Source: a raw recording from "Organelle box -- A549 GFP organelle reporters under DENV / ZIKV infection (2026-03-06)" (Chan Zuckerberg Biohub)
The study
Live A549 human lung adenocarcinoma cells, each well carrying one of six GFP-tagged organelle markers, were imaged in 3D on a spinning-disk confocal. There were four conditions: two uninfected wells, a dengue-virus well and a Zika-virus well. The collection allows organelles and cell shape to be compared with and without infection.

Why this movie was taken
It is one field of an uninfected control, well B5, for the ATP1B3 marker (18 control fields in wells A5 and B5; 9 dengue and 9 Zika fields). It was not chosen for what it shows. Left: GFP-tagged ATP1B3, a plasma membrane marker, as a maximum projection that may not span the whole cell depth; gamma 0.7, and the brightest parts can saturate. Right: label-free phase of the same field, one plane, reconstructed from brightfield. No virus was added and no channel reports infection. Four frames, at 0, 6, 12 and 18 h after the first; 0.353 µm per pixel, each panel about 210 µm wide. Cells can move, divide or detach unseen between frames. Bleaching, drift and focus are uncorrected. Fields of one well may overlap.

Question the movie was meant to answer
Without virus, how do the cells' number, shape, arrangement and ATP1B3 signal compare across the four time points, as a baseline for the infected wells?

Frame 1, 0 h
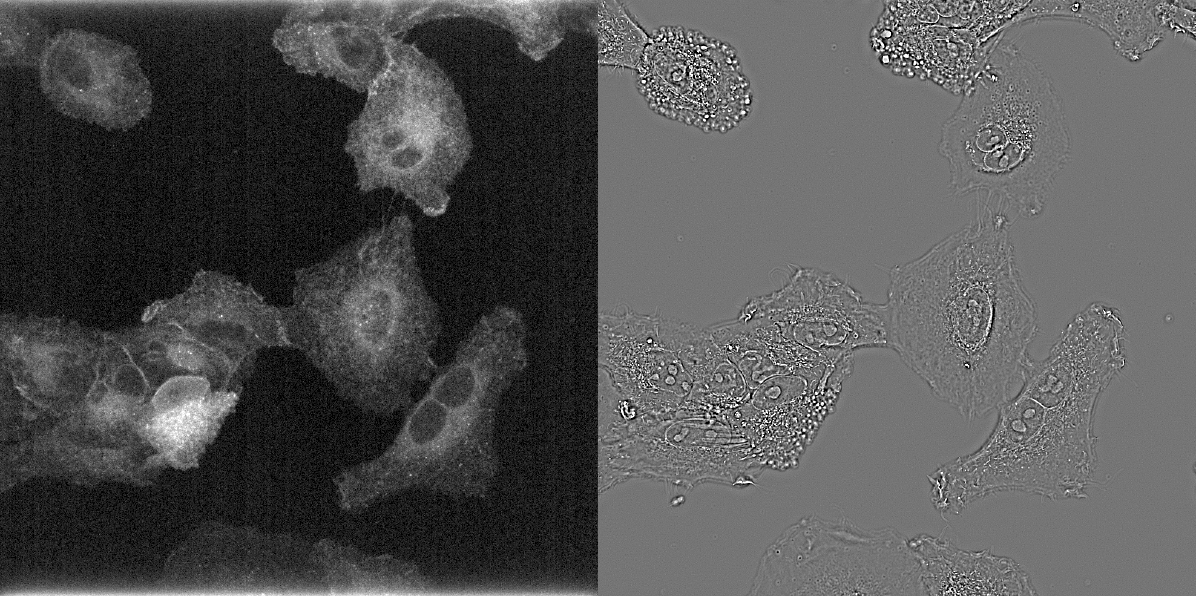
These A549 cells, a lung adenocarcinoma line of alveolar epithelial origin, carry GFP on ATP1B3, the β3 subunit of the Na⁺/K⁺-ATPase. From other work, the β subunit pairs with the catalytic α subunit in the endoplasmic reticulum, helps it fold and accompanies it to the plasma membrane (PMC8192048), where the pump exports three Na⁺ for every two K⁺ imported. That gradient sustains cell volume, membrane potential and Na⁺-coupled transport. With no virus added, this field asks how much cells move, divide and redistribute the marker on their own over 18 h.

At the start the cells are sparse, spread and attached, with a crowded island beside open substrate. ATP1B3 covers their surfaces and sharpens into lines where neighbours meet, as expected where two membranes stand edge-on. Perinuclear haze, nuclear rims and scattered puncta suggest additional pools in the ER, nuclear envelope and secretory or endocytic vesicles. One cell at the island's margin is far brighter, through higher expression or greater thickness. Fine strands link the central flat cell to its neighbour above, probably retraction fibres left as they moved apart. Two cells appear to hold paired nuclei. The brightest cell, the upper-left cell and one at the top have margins studded with refractile knobs about 2 µm wide that form the cell outline and scallop the ATP1B3 edge, so many are probably membrane blebs, pushed out by cortical contractile pressure (PMC3989058); finer grains inside could be vesicles or lipid droplets. The uninfected population is already heterogeneous.

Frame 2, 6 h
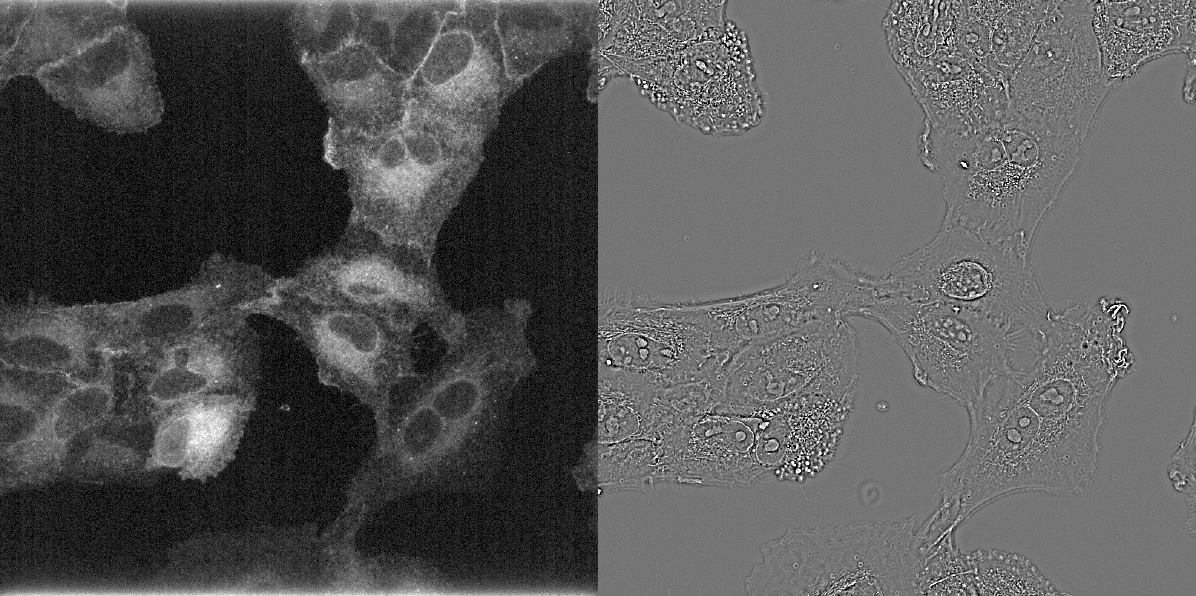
Over these six hours the scattered A549 cells have joined into a connected network, by migration and probably division, and cover about ten percentage points more of the field. Two smaller cells, each with one nucleus, now sit where the broad flat cell lay. Mitosis followed by respreading fits comfortably within 6 h, and each new nucleus is smaller than the old one, but a neighbour could have moved in. The binucleate cell above has spread down to meet them, closing the gap the fine strands had spanned; whether those strands were retraction fibres or exploratory contacts stays open, since cells can part and meet again. More cells crowd in above, with ATP1B3 lines at their borders showing close membrane apposition, and the first edges of others show at the right.

The lower-right cell has reached the cells below with a tapered process, while its opposite tip is thrown into membrane folds. It and the upper cell still hold paired nuclei. In the lower-right cell the line between them is no longer than the contact of the two nuclear rims, and in the upper cell a single perinuclear ATP1B3 pool lies beneath both, though a border from the cells above runs down almost to their junction; binucleation is likely in both. ATP1B3 now looks stronger beside several nuclei, from more ER–Golgi cargo, thicker cell bodies or a focus shift. The brightest cell, its margin still knobbly, persists, so these features arise without virus.

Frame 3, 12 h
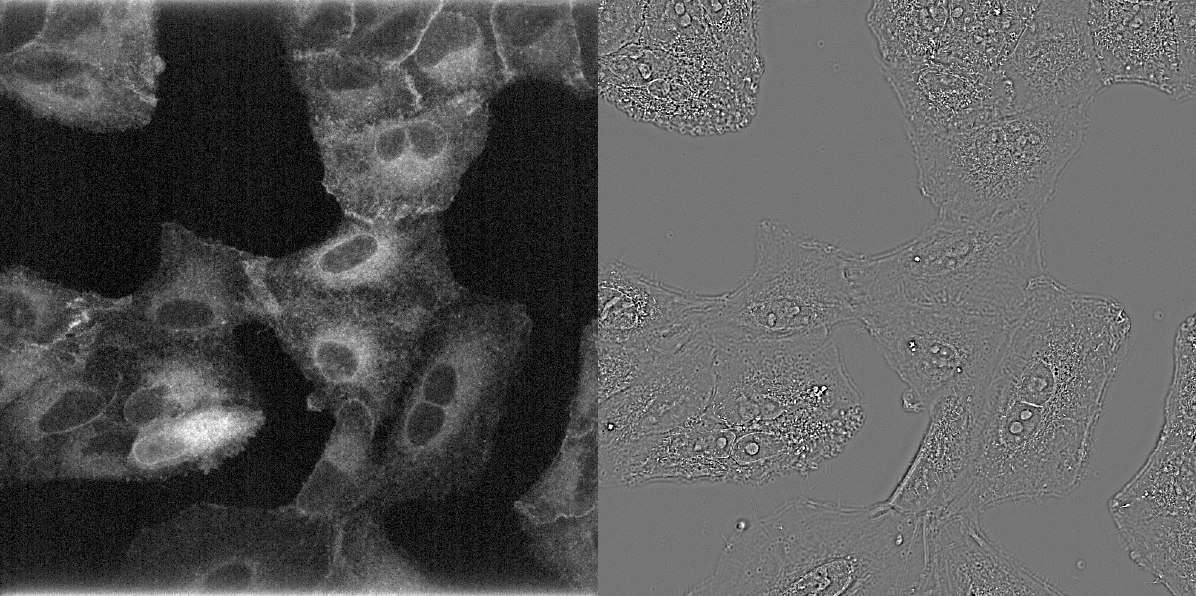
The A549 cells are now consolidating their contacts while still spreading over open substrate. The thin bridge between the left island and the central pair has broadened into a band of ATP1B3, probably overlapping or folded membranes, while a sharp line now marks where the upper binucleate cell meets the central pair. Closely apposed membranes would produce this without more pump per area.

A narrow cell with one nucleus now occupies the gap where the lower-right cell's tapered process lay. It may have migrated in or been hidden under neighbours at 6 h, so part of that process may have been its own. Its straight free edge suggests actomyosin tension. The lower-right cell has broadened and its folded tip has flattened, consistent with retraction and respreading; its paired nuclei persist, as do those of the upper cell, now clear of the borders above and sharing one perinuclear ATP1B3 pool, which strengthens binucleation.

The brightest cell has elongated from about 31 to 41 µm while narrowing, so its bright area and mean signal change little; this fits stable high expression but does not exclude thickness. In the upper-left cell the marginal knobs have become smaller, as expected if blebs subside while it spreads. At the right, the edge that showed at 6 h has advanced into a group of at least two cells with an ATP1B3 border between them. No cell shows mitotic rounding, so the division rate remains unknown.

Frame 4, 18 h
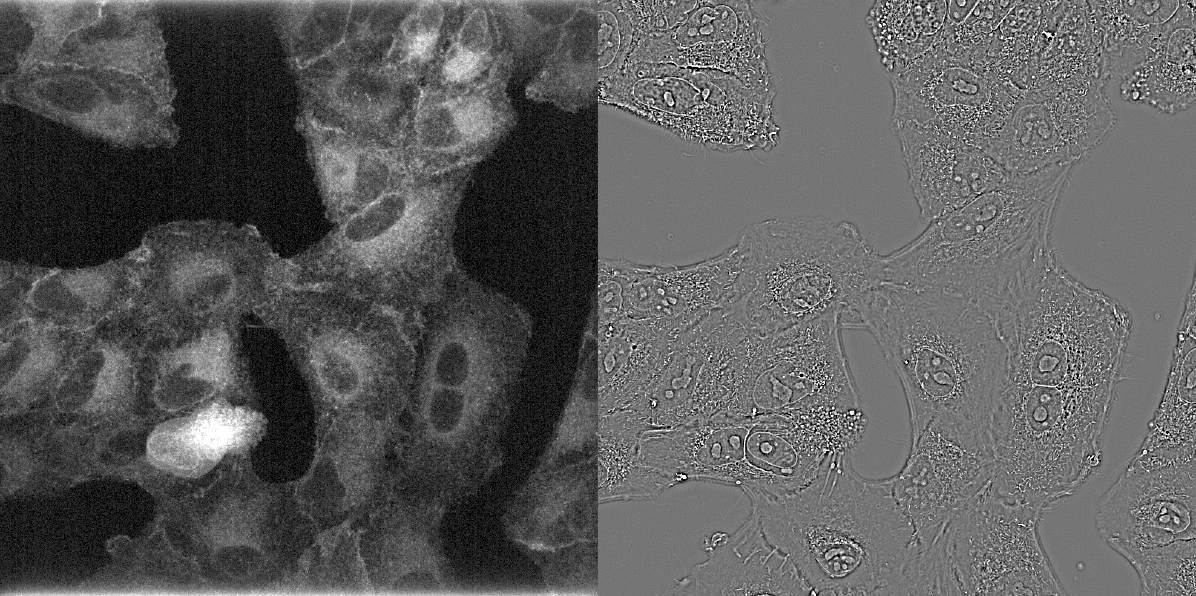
The A549 cells are closing ranks into a more continuous sheet. The broad lower cell has spread up to meet the left island and the narrow cell, which has widened, so the former channel is now an enclosed gap. Its smooth, concave border suggests actomyosin tension, although closure itself is not seen. The lower cell's outer margin has drawn inward and a ruffled neighbour now occupies that ground; short fibres crossing their shared border are probably retraction fibres or adhesions between the two.

The brightest cell keeps nearly the same length (about 39 µm against 41 µm) but has a smoother, rounder rear, with beaded straight fibres beside it that suggest a withdrawn edge. Its ATP1B3 is at least a fifth brighter, a lower limit because part of it now saturates, while the field's typical cell signal rises only slightly. It keeps an intact nuclear rim, so this is not mitotic rounding past envelope breakdown. High expression plus a change in thickness or focus fits.

The upper binucleate cell is gone, and its place is held by two cells, each with one nucleus wider than either of the pair (about 14–16 µm against 11–13 µm) and its own perinuclear ATP1B3 pool. In other lines most binucleate cells can enter mitosis (PMC3208627), so it may have divided into two tetraploid daughters, but immigration or overlap is not excluded. Two small cells above them have intensely bright perinuclear pools and could be recent sisters. The lower-right cell keeps paired nuclei without an ATP1B3 border beyond their contact. Uninfected cells thus crowd, change shape and vary in marker brightness, which the virus wells must be judged against.

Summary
These A549 cells maintain their ion gradients and volume through the Na⁺/K⁺-ATPase, whose β3 subunit is tagged here. From other work, β subunits help the pump fold in the ER and reach the surface (PMC8192048). ATP1B3 marks surfaces, cell borders and perinuclear pools throughout.

At 0 h a crowded left island, a few spread cells and small groups are separated by open substrate. By 6 h they have joined into a network, with two single-nucleus cells where one broad cell lay, after probable division or immigration. By 12 h contacts have broadened, a narrow cell occupies the lower gap and a group at the right edge, first glimpsed at 6 h, has advanced. By 18 h the lower cell has joined the island, enclosing a smooth-edged gap, and two single-nucleus cells stand where the upper binucleate cell was. The brightest cell elongates by 12 h, then brightens with little change in length. Open substrate remains, and no frame catches a cell in clear mitosis, so division and migration cannot be separated.

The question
The movie answers partly. Visible cell number rises, from about 17 to a little over 30 by approximate hand count, although entry across the field edges contributes, and cells go from covering just under half of the field to about three quarters. Isolated, spread cells (0 h) become a network (6 and 12 h) and then a more continuous but incomplete sheet (18 h), while individuals spread, retract or elongate. ATP1B3 keeps its surface, border and perinuclear pattern, with border lines clearest at 6 and 12 h and more bright perinuclear cells at 18 h. The typical signal within cells stays within roughly a tenth across the four times, while brightness varies widely between cells. Thickness, focus, projection and saturation prevent reading these changes as protein amount. One field with no infected comparison cannot establish the baseline alone; the other 17 control fields are needed.

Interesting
First, two binucleate cells seem to differ in fate. The lower-right cell keeps paired nuclei in all four frames; the upper one is replaced between 12 and 18 h by two cells with larger single nuclei, as if it had divided. In A549 cells, failed cytokinesis can trigger p53-dependent arrest (PMC5287111), yet other work finds most binucleate cells of several lines entering mitosis (PMC3208627). Persistence of the lower-right pair is certain, its arrest a guess, and the upper division plausible but unseen. A faint phase line between the lower-right nuclei leaves two tightly joined cells possible. A membrane dye, p21 staining and frequent imaging with a cell-cycle reporter would test this.

Second, one island cell is the brightest at every time point, most strongly at 18 h, when it gains at least a fifth without shortening much. This probably reflects high reporter expression plus a change in thickness or focus, perhaps with stress. I am moderately sure. Volume-normalised 3D GFP, β3 and α1 immunostaining and a viability dye would separate these.

Third, refractile knobs about 2 µm wide stud the margins of several cells at 0 h, notably at upper left, and fade there as that cell spreads, while other margins at the top show them at 18 h. Because the ATP1B3 outline follows them, many are probably plasma-membrane blebs and not internal granules. I am moderately confident, since focus changes and internal droplets may be mixed in. Imaging every few seconds with a myosin or ROCK inhibitor, plus a neutral-lipid dye, would tell.

